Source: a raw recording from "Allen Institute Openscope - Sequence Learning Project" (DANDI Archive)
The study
Head-fixed mice on a running wheel passively watch three 2 s natural movie clips (A, B, C) while two-photon microscopy images four visual cortical areas, to ask whether neurons come to predict a trained A-B-C sequence.

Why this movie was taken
One of many recordings, not chosen for its content; random-order session with no earlier training on record, 65 min in. Awake female mouse 703102 (129 days; Cux2-CreERT2;Camk2a-tTA;Ai93), primary visual cortex, 149 µm deep. GCaMP6f in upper-layer excitatory neurons brightens when a cell fires. Left: fluorescence, fixed contrast. Right: same field as dF/F over each pixel's clip median, 0% black to +82% white; flickering speckle is noise. Pixels 1.19 µm; 142 frames, about 0.42 s apart (4 raw frames averaged), 0-59.32 s; single plane, motion-corrected, smoothed, so single spikes are not resolved. Stimuli every 2 s, first onset -1.2 s: grey,C,C,A,B,C,grey,B,C,grey,B,B,B,C,C,C,grey,grey,grey,B,A,A,B,A,A,B,C,grey,A,A,C. Running 24-30 cm/s in the first 9 s, then 44-60. Orientation may be rotated or mirrored.

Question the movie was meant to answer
Which cells change in fluorescence, when, and is there any relation to clip, grey screen or running?

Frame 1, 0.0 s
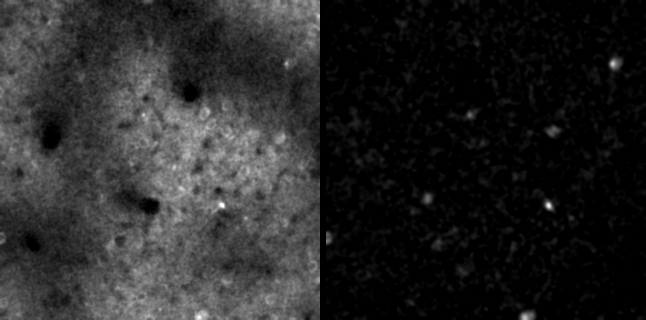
These are layer 2/3 pyramidal neurons of primary visual cortex, packed among their own dendrites and axons and threaded by blood vessels. GCaMP6f fills the cytoplasm but is largely kept out of the nucleus, so many somata appear as faint rings within a hazy glow of labelled neuropil, while vessels, which lack the indicator, leave dark oval gaps. When one of these neurons fires, calcium enters through voltage-gated channels, binds GCaMP6f and brightens the cell. The signal decays over hundreds of milliseconds, so it reports recent firing, not single spikes. In other work, these cells fire sparsely, each preferring particular visual features, and running often raises their gain. The experiment asks whether clips A, B and C recruit distinct cells; in this untrained, random-order session, no learned A-B-C prediction is expected.

The screen has now been grey for about 1.2 s and the mouse is running, yet the population is not silent. Roughly half a dozen sites stand above their own medians. The brightest is small and compact, possibly a soma cut off-centre or a dendrite; next come two soma-sized sites, one cut by a field edge and one in the dim tissue near another edge. Most neurons stay near baseline. The active few could reflect spontaneous or running-related firing, a response to grey, or residual calcium from an earlier clip; one frame cannot separate these.

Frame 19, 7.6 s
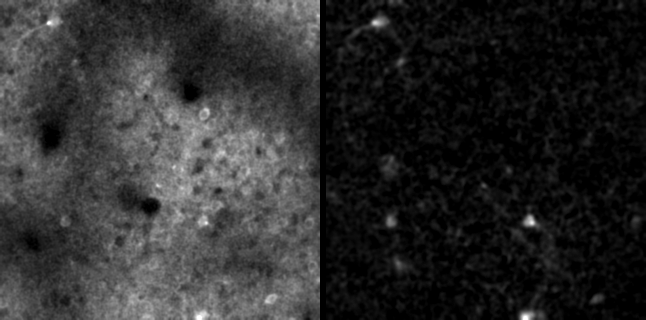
Firing passes from one small set of layer 2/3 neurons to another while most of the population stays near baseline, and some of it already repeats. As the first grey gives way to C, at 0.8 s, a neuron cut by the field edge flares from baseline and then fades over about 1 s. Late in that C, at 2.5 s, a soma beside a vessel flares strongly. It is quiet midway through the second C, then fires strongly again at 4.2–4.6 s, 1.4–1.8 s into the clip: the same passage. A soma at another edge peaks at 2.9 and 5.0 s, just after each C ends. Around the switch to A several cells brighten, including another perivascular soma and one near a field corner. The corner cell stays bright late into A, implying continued firing, while the perivascular one fades. In B, both are near baseline and new cells are active, one with calcium visible along a process, probably a dendrite.

This suits neurons tuned to passing movie features, though two trials could coincide by chance. One soma active in grey is bright again in B, so it is not clip-exclusive. Running stays at 24–30 cm/s, so speed alone poorly explains the turnover.

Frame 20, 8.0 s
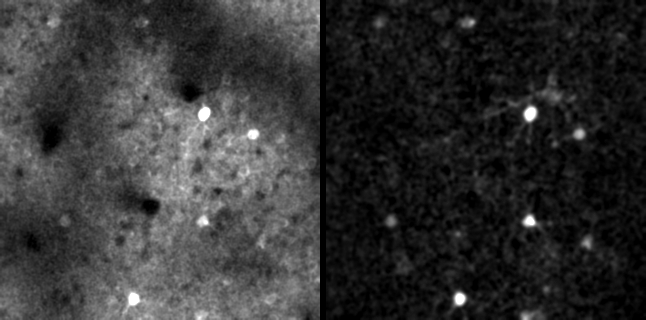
Midway through clip B, a different group of layer 2/3 neurons fires strongly within one 0.4 s step. A soma near a vessel, only a faint ring at 7.6 s, now saturates the display, as does a second soma near the field edge; a third, neighbouring the first, brightens more moderately. Such abrupt rises suggest short bursts rather than isolated spikes, though spike counts cannot be read here.

Thin processes also light up below the perivascular soma, probably its basal dendrites filled with calcium by back-propagating action potentials. The branched signal above it could be more of its arbor or another cell's.

One neuron already active at 7.6 s strengthens, while the cell with the bright process and another at the field edge fade, as expected once firing stops and GCaMP6f releases calcium. No new clip has started and running remains in its slower range, so changing content within B is a plausible driver, but spontaneous firing remains possible until B repeats.

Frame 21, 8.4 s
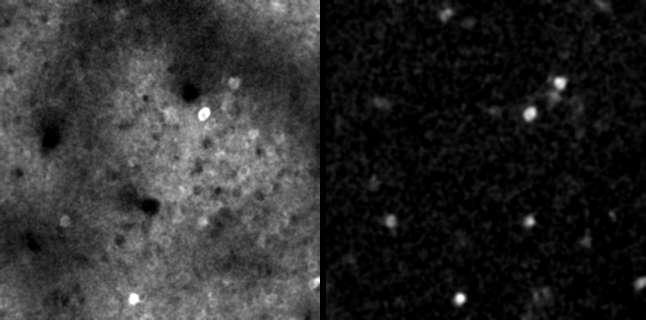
Late in the same B clip, firing moves on again. The perivascular soma is past its peak: it has dropped out of saturation in dF/F, and its indicator-poor nucleus shows again inside a bright cytoplasmic ring. Its fine basal dendrites have already sunk into the noise, probably because thin processes, with more membrane per volume, clear calcium faster than the soma, and because their weaker signal is lost sooner. The moderately active neighbour is back near baseline and the previously strengthening neuron has dimmed, so neither is likely to have kept firing strongly.

The soma near the field edge stays very bright, from either continued spiking or slow decay of a larger transient. Meanwhile a soma in the dim tissue about 50 µm from the perivascular one, and others at two field edges, brighten anew. The first sits beside the remaining hazy patch of the earlier branched signal, so some of that arbor may be its own. With clip identity and running range unchanged, the turnover still suits passing movie features, though spontaneous firing remains possible.

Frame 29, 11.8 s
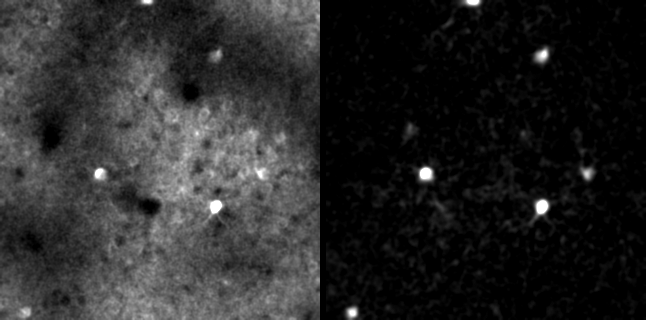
Layer 2/3 firing nearly stops, then restarts, partly in neurons seen before. The cells active late in B are fading as C begins at 8.8 s, when a compact site lights briefly, and by 9.7 s almost the whole field sits at baseline. Mid-C therefore drives few of these neurons. Running has about doubled around then without an immediate population-wide rise, so speed alone does not set activity here.

Late in C, two somata beside different vessels climb over two successive samples, suggesting sustained spiking. One is the cell that fired late in both earlier C clips; the other joined it in the second, so both look tuned to that passage. The edge soma that peaked just after the earlier C clips does so again at 10.9 s.

The strongest firing then comes during grey, which began at 10.8 s. The edge neuron that flared as the first grey ended fills a long process, probably a dendrite, while a cell in the dim tissue brightens. By 11.8 s, two weakly raised somata saturate, one showing basal dendrites, the other adjoining a late-C cell that has faded. The edge neuron stayed silent when C or A followed C, so the end of C alone does not trigger it; grey, faster running or spontaneous firing could. Moving clip content cannot directly drive it.

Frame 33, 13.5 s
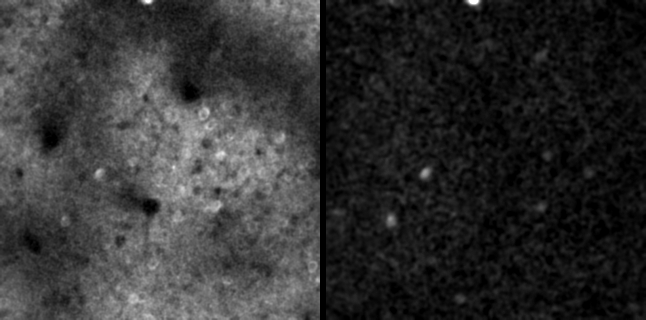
Most of the layer 2/3 neurons that fired during grey now fall silent, though on different schedules, so each cell's own spiking seems to set when its calcium clears. The field-corner cell fades first, and the one in dim tissue declines steadily. The soma with basal dendrites loses their signal by 12.6 s, yet stays saturated until then before dropping sharply at 13.0 s. This plateau suggests continued spiking, though display clipping could hide an earlier decline. The other strongly active soma fades more gradually. The edge neuron remains saturated as its process dims, probably because it keeps firing into B.

B began at 12.8 s, after much of this decline was under way, so B cannot have started it. Only one new soma is clearly raised by 13.5 s, one that was also modestly active midway through the first B. The diffuse dF/F rise beginning here also came midway through that B; it adds similar raw signal to dim and bright tissue without displacing the cells, which points to stray screen light, perhaps with neuropil activity, rather than somatic firing. Running stayed fast, so speed alone does not sustain firing.

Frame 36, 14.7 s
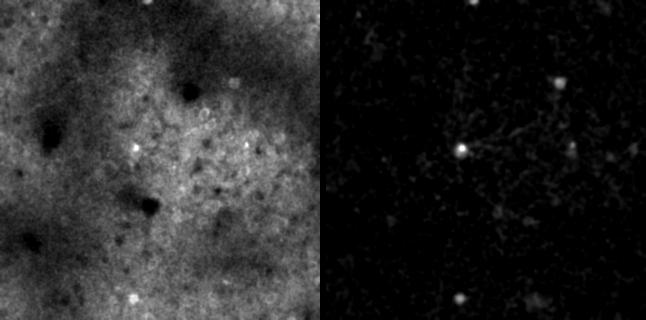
Midway through the second B, several layer 2/3 neurons from the first B fire again at the same clip times. The soma near one field edge that saturated 1.2 s into the first B, barely raised at 13.5 s, saturates by 13.9 s, 1.1 s into this one, with a short process lit beside it, probably a dendrite. It stays saturated for another sample and drops by 14.7 s, which suggests a burst with little firing afterwards. Another soma, modest in the first B, now flares to saturation but fades sooner. As both decline, the dim-tissue soma that appeared 1.6 s into the first B peaks at 14.3 s, 1.5 s into this one. The perivascular soma that dominated the first B stays quiet, so not every response repeats; a hazy branched patch returns above it without it, so that arbor probably belongs to another cell.

The neuron carried over from grey keeps dimming, so its firing has probably waned. By 14.7 s, about when C begins, the compact site also seen at the previous B-to-C switch brightens, with a faint thin process apparently leading from it: probably a small neuron section, or a dendrite seen end-on.

This repeated order, at about twice the earlier running speed, favours B's passing content over spontaneous firing.

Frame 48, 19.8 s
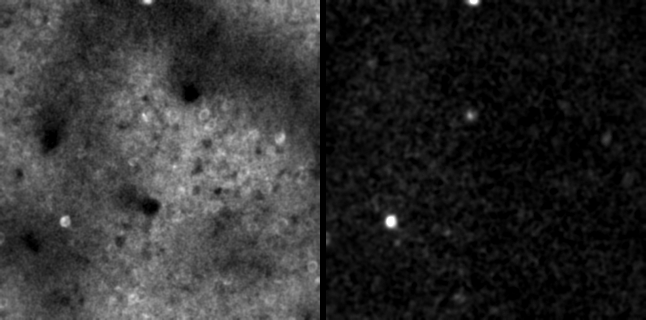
Screen grey recruits a partly repeatable set of layer 2/3 neurons, and late C again recruits its own. The compact site lit at the end of B is silent by 15.6 s, when C drives only weak firing. Late in C, at 16.4 s, the perivascular soma seen late in every earlier C saturates with several proximal dendrites lit around it, suggesting a burst with calcium spreading into them. By 17.2 s, in grey, it has largely faded.

During grey other cells take over. The edge neuron strongly active in the previous grey saturates again by 18.1 s, with a process apparently leading toward it, and stays bright into B. The dim-tissue soma from that grey returns, as does a third cell active then, while a soma near the opposite field corner from last time's corner cell is new. The edge neuron has now fired in all three greys, which favours a response to grey over chance, though the two fully seen greys both followed C.

One second into B, most of these cells have faded and the soma that saturated 1.1 s into the previous B saturates abruptly again. Running stayed fast, so speed alone does not explain the switches.

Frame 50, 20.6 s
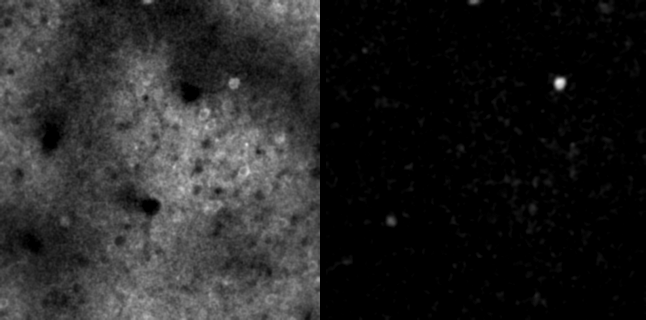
Late in this B clip, layer 2/3 firing passes to a single dim-tissue neuron as the earlier cells shut down. This soma near a vessel, at baseline at 19.8 s, rises modestly by 20.2 s and strongly by 20.6 s, so it probably spikes across both samples. It lies at the same position, and fires at the same clip time, about 1.4–1.8 s after B onset, as the dim-tissue soma late in both earlier B clips. Three repeats in three B clips make a clip-locked response likely.

The soma saturated at 19.8 s falls sharply within 0.4 s and keeps fading, as GCaMP6f would after a brief burst. A compact site disappears in that first step, while the field-edge neuron stays bright to 20.2 s before dimming.

Background dF/F drops at 20.6 s, as it did late in the earlier B clips, and the cells stay in place; this loss of diffuse signal cannot produce the new soma's rise. Running stays fast, so the handover fits passing B content better than speed.

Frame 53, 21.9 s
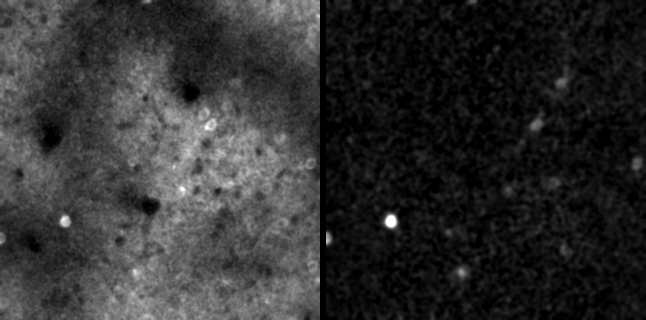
Layer 2/3 activity drops almost to silence at the change from one B to the next, then restarts as the second B develops. The dim-tissue soma near a vessel loses most of its signal by 21.0 s, so its late-B firing was brief. One soma near a vessel brightens at 21.5 s and saturates at 21.9 s, about 1.1 s after B onset. It is the cell that saturated 1.0–1.1 s into the two previous B clips and was modestly raised in the first, so it now shows a clip-locked response in four of four, as expected of a neuron tuned to a particular passage of B.

A compact site and a field-edge soma also light up by 21.5 s. By 21.9 s another soma brightens modestly, with a faint process alongside, probably a dendrite. The diffuse dF/F rise midway through B has come back each time while the cells stay in place; recordings from another mouse and another visual area show a similar B-locked rise, so stray screen light probably contributes beside clip-driven neuropil, and the weakest signals are less secure. Running stayed fast, so speed poorly explains this timing.

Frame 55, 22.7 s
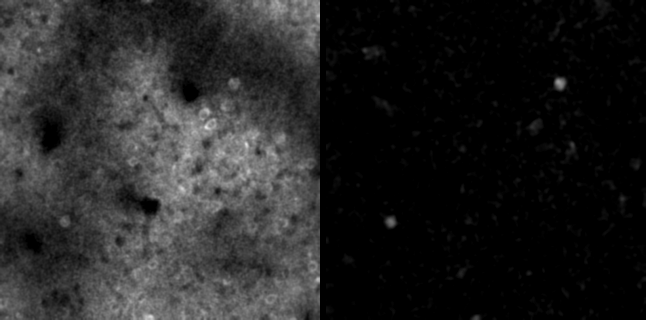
Late in this B clip, layer 2/3 firing passes again from one neuron to another, in the same order as in earlier B clips. The soma that saturated at 21.9 s fades steadily over the next two samples, as expected when firing largely stops and calcium is cleared. Meanwhile, a soma in dim tissue beside a vessel, weakly raised at 21.9 s, brightens by 22.3 s and stays bright at 22.7 s, 1.5–1.9 s after B onset. It is the dim-tissue cell seen late in all three earlier B clips. Together these cells mark successive passages of B, which is stronger evidence for clip-locked firing than either cell alone.

The soma with the faint process strengthens briefly at 22.3 s, then dims, while the field-edge soma and compact site are already largely gone by 22.3 s. Background dF/F drops at 22.7 s, as it has late in every B, without movement of the cells; a general drop cannot explain the soma that stays bright. The next B starts at 22.8 s and offers an immediate test.

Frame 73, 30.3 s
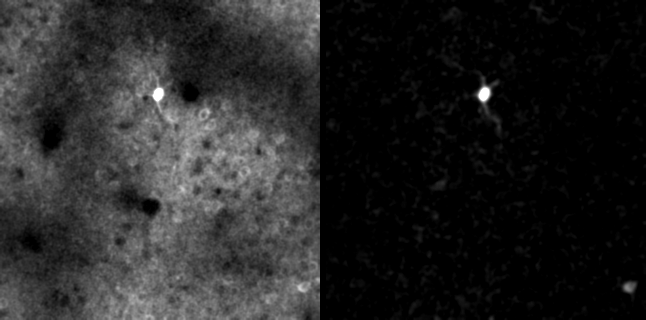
A perivascular layer 2/3 neuron is tuned to a late passage of C. It saturates at 26.5 s, about 1.7 s into C, falls to near baseline midway through the second C, saturates again at 28.2–28.6 s, 1.4–1.8 s into that clip, and again at 30.3 s, 1.5 s into the third. It is the cell that fired late in all four earlier C clips, so it has not missed one. At its peaks its proximal dendrites light up, as expected if a burst of back-propagating spikes carries calcium into them. A field-edge soma again peaks just after C ends, at 26.9 and 29.0 s, although another C follows.

The B pair also holds. The mid-B soma saturates 0.8–1.2 s into this clip, and the dim-tissue cell is strongly lit at 24.4 s and still saturated at 24.8 s, as C begins. Recurrence at matching clip times, despite consistently fast running, favours movie content over spontaneous firing; in other work nearly all mouse V1 neurons fire in particular movie segments (PMC10619982). Nothing here requires learned prediction. Near a field corner, neighbouring somata prefer different times: one fires 0.5 s into the second C, another, seen in earlier C clips, 1.5 s into the third.

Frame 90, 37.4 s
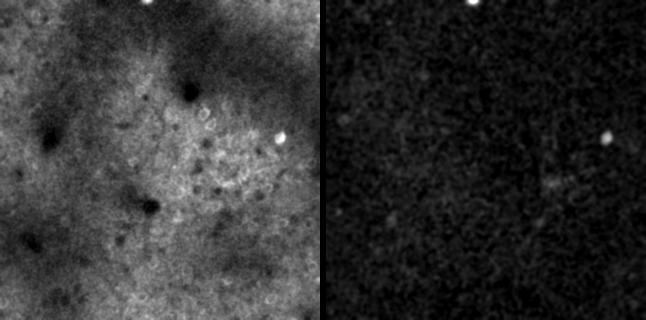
A small set of layer 2/3 neurons fires through three consecutive greys, so a blank screen does not silence them. The late-C perivascular cell is nearly back to baseline 0.8 s into grey. The edge neuron of every earlier grey is quiet then, but saturates by 32.4 s and stays so to the end of grey, with its process lit again at 34.9 s. GCaMP6f decay alone could not hold that signal for over 4 s, so it must keep firing. It persists in greys that follow grey, which strengthens its link to the blank screen; it could be a cell normally suppressed by visual contrast.

A soma at the border of the dim tissue also stays raised from 31.6 s and strengthens late in grey. Others are briefer but not random: a soma saturated at 32.4–32.8 s is one that saturated in the grey after 10.8 s, a dim-tissue cell at 34.5–34.9 s fired in both previous greys, and a corner cell at 35.3 s fired at 18.5 s. Their timing within grey varies, so spontaneous or running-related firing may decide when they fire.

The border cell peaks at 37.0 s, 0.2 s into B. By 37.4 s it and the edge neuron remain bright, and the usual diffuse rise of early B raises the speckle.

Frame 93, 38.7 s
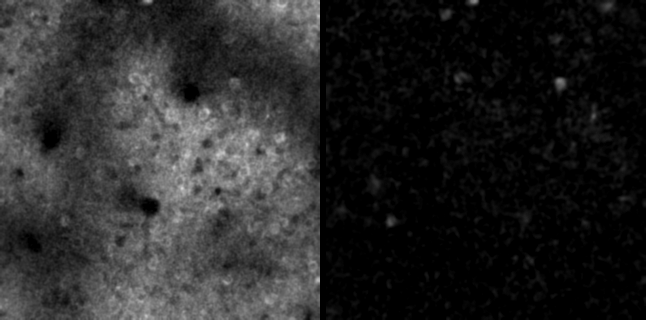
The return of B after 14 s brings back two layer 2/3 neurons in the same order as before. A soma near a vessel, barely raised at 37.4 s, saturates at 37.9 s, 1.1 s into the clip, then fades stepwise, as after a brief burst. As it fades, a soma in dim tissue beside another vessel brightens at 38.3 s and stays raised at 38.7 s, 1.5–1.9 s into B. These are the two cells of the five earlier B clips. Because B now follows three greys, its own content explains this order better than the preceding clip or speed.

The two neurons persistently active in grey shut down: the border soma first, the edge neuron more slowly, which fits suppression of their firing by movie contrast. A compact site flares only at 37.9 s.

Background dF/F rises midway through B and falls late, as in every earlier B, while the cells move by well under half a micrometre; screen-light leak and clip-locked neuropil activity remain likelier than a focal shift.

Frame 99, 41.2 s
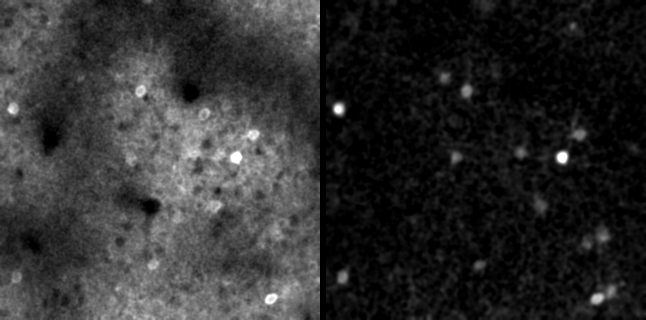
Clip A recruits its own sequence of layer 2/3 neurons, and its opening repeats. The late-B cell is lost as A starts. By 39.1 s, 0.3 s into A, a compact soma saturates; cells at a field edge and near a corner are modestly raised. By 39.5 s a perivascular soma joins in. Another soma peaks at 40.0 s with a process lit beside it, and a different cell takes over at 40.4 s.

A restarts at 40.8 s, when a further soma saturates, then largely fades within 0.4 s; given visual latency, it probably fired to late A. At 41.2 s the same compact, edge, corner and perivascular cells are lit together, the edge cell much more strongly than before. A neighbouring corner soma, absent at the first opening but active through the first A of the recording, now outshines the repeating corner cell. Because one A followed B and the other A, early-A content explains this better than B's offset. The compact and edge cells were silent at the 4.8 s A, during slower running, so gain evidently varies between trials.

Background dF/F also rises early in each A and sinks between, which fits clip-locked neuropil or screen light. Running stays fast throughout.

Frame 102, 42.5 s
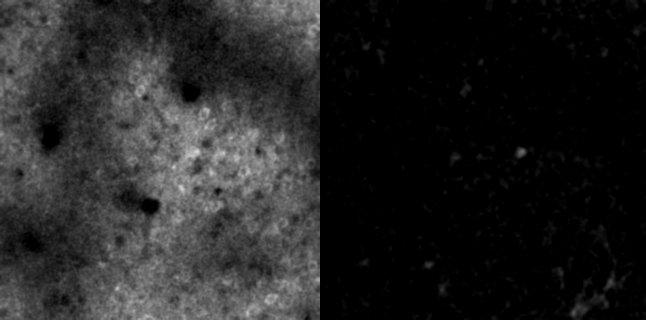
Layer 2/3 neurons fire in turn through the second A, then fall almost silent before it ends. At 41.7 s, 0.9 s into the clip, the compact soma and the field-edge cell are already fading, while the perivascular soma saturates with a short process faintly lit beside it and another soma strengthens. The corner cell stays bright a sample longer than the edge cell. By 42.1 s, 1.3 s into A, a central soma, weak before, flares abruptly, and a ring-shaped soma in the dim tissue appears. The central cell is not the soma that peaked at 40.0 s, at about this clip time, but it, the ring-shaped cell and another cell in the dim tissue were all raised then, so part of the mid-A group repeats, with different members strongest.

At 42.5 s only the central soma is clearly raised, and weakly. The whole background dF/F drops too, as it did late in B, so some of this apparent silence is not somatic. Even so, no cell takes over as one did at this point in the first A: the early responses repeat better than the late one, with running still fast.

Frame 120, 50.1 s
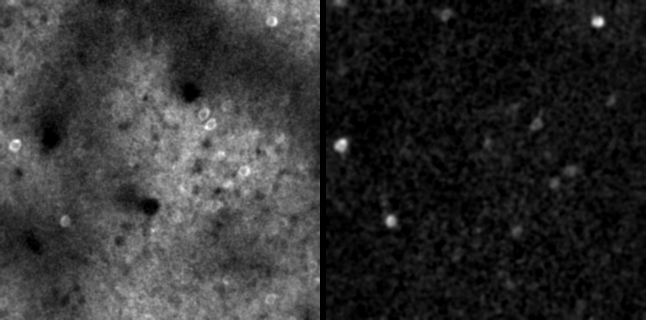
The B and A responses of layer 2/3 neurons return as the clips alternate, strengthening the link to movie content. At 43.8 s, 1.0 s into B, a single soma near a vessel saturates. It is silent in the intervening A samples, then bright again at 49.6–50.1 s, 0.8–1.3 s into the next B; it is the mid-B cell of every earlier trial. The dim-tissue late-B cell peaks at 44.6 s and is still raised at 45.0 s, as A begins.

The early-A compact soma is weak 0.2 s into the first A but bright at 47.1 s, 0.3 s into the next, together with the early-A edge cell, which was silent in the first; by 47.5 s both are fading. Their gain therefore differs between trials of the same clip. The ring-shaped dim-tissue cell of mid-A returns at 48.0 s. Another soma, raised late in the first A, lingers weakly into the second. By 48.8 s nearly all somata are quiet, as at 42.5 s.

Two edge somata join the mid-B cell by 50.1 s, from trial variability or slightly later clip content. The diffuse speckle of mid-B is again present, with cell movement under half a micrometre. Running stays fast.

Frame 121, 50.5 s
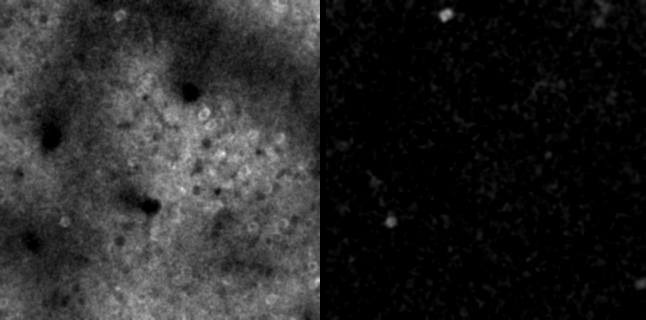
Late in this B clip, layer 2/3 firing passes once more to another neuron, but not to the usual one. A soma in the dim tissue at a field edge, faintly raised at 50.1 s, brightens by 50.5 s, 1.7 s into B, probably with a short burst. It sits far from the late-B cell of the seven earlier clips, which stays silent here; the same edge soma was, however, lit 1.5–1.6 s into B at 8.4 and 38.3 s, so it is a second, less reliable late-B neuron. A soma at another edge also brightens, more modestly.

The mid-B cell dims but keeps a clear signal, as GCaMP6f would once firing slows. The two edge somata that had joined it drop almost to baseline in one step, so they probably stopped firing. The background falls as at the end of every B while the cells stay in place, so little of this needs a focal shift. Clip and fast running are unchanged, so B's passing content remains the better explanation for the handover, with trial-to-trial variability deciding which late-B cell responds.

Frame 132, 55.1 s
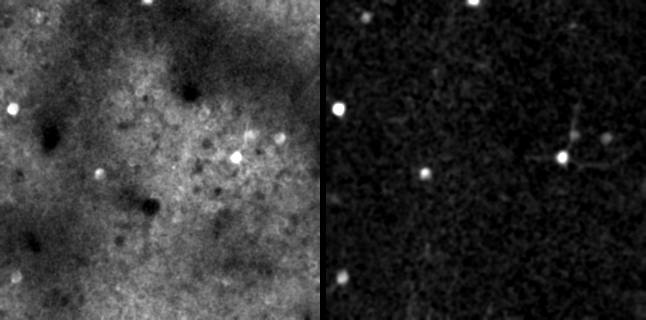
The late-C and grey responses of layer 2/3 neurons both return, now after a gap of about 20 s. A soma near the field corner fires strongly 0.5 s into C and is gone by 52.2 s; a perivascular soma that dominated the first B fires at 51.7 s. The late-C cell is bright with a short process lit at 52.2 s, saturates at 52.6 s and fades stepwise once the screen turns grey. The edge soma that peaks just after C does so again at 53.0 s.

Grey starts quietly. By 54.3 s the edge neuron of every earlier grey saturates with its process lit, though this grey again followed C. A soma active in the greys after 10.8 and 30.8 s is bright through late grey into A, so it probably keeps spiking, and the corner cell of two earlier greys also returns. The border soma is already raised early in C, so it is not grey-exclusive.

Between 54.3 and 55.1 s one soma fades as a neighbour saturates with several dendrites lit. That neighbour is the compact early-A cell, and two edge somata bright with it 0.3 s into A were lit with it at 41.2 s. As this A follows grey, its opening content is the best explanation. The early-A background rise lifts the speckle. Running stays fast.

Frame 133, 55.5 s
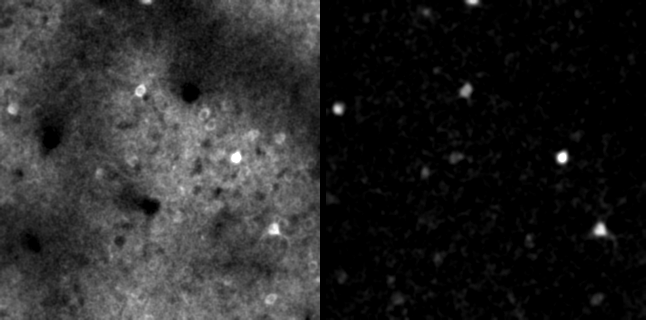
About 0.7 s into A, layer 2/3 firing passes to two more neurons as most cells active at clip onset quieten. An angular soma, at baseline at 55.1 s, brightens strongly with a thin curved process leading from it, probably a dendrite carrying calcium from a burst. It is the soma that peaked with a process lit 1.2 s into the A at 38.8 s, so it fires in A but not at a fixed clip time. A ring-shaped soma near a vessel rises more moderately; it is the perivascular cell that joined the early-A group at 39.5 s, also 0.7 s into A.

The soma active through late grey is almost back to baseline, so its firing probably stopped around A's onset. The strongly active compact soma stays saturated although its dendrites have vanished. One edge soma dims, while another nearly disappears, as it also did within one sample of its 41.2 s response.

Background dF/F falls, as it has by 0.7 s into every earlier A after rising near onset, while the cells stay in place. That matches clip-locked screen light or neuropil activity and does not explain the somatic rises. Running stays fast.

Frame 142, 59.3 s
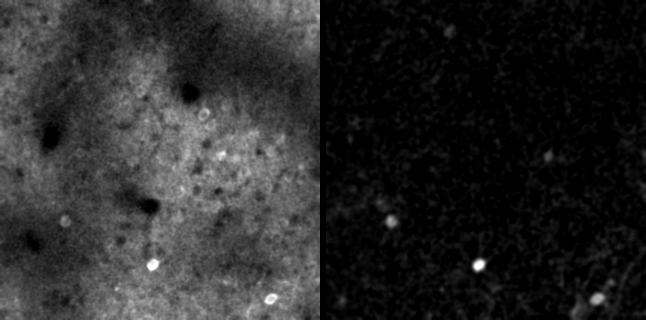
Clip A's opening recruits much of the same layer 2/3 group again. The group is almost silent by 56.4 s, as it was late in other A clips, and stays quiet at the restart. At 57.2 s, 0.4 s into the second A, the compact early-A soma saturates again, one field-edge soma brightens and the perivascular ring cell is weakly raised, strengthening at 57.6 s as the others fade. This repeats the order at 39.1–39.5 and 55.1–55.5 s; since one A followed B, one grey and one A, shared content is the best explanation. The angular soma does not clearly repeat. By 58.1 s these cells have faded and only weak, scattered somata remain.

A soma below a vessel, faint at the end of the first A, is bright as C begins at 58.9 s, too early to be driven by C, so it probably fired to late A, as it did at 40.8 s. It saturates by 59.3 s, implying continued firing. The corner soma also brightens then, 0.5 s into C, repeating its response at that time at 27.3 and 51.3 s. The mid-B cell is raised too, so it is not strictly B-exclusive. Background rises early in A as in every A; running stays fast.

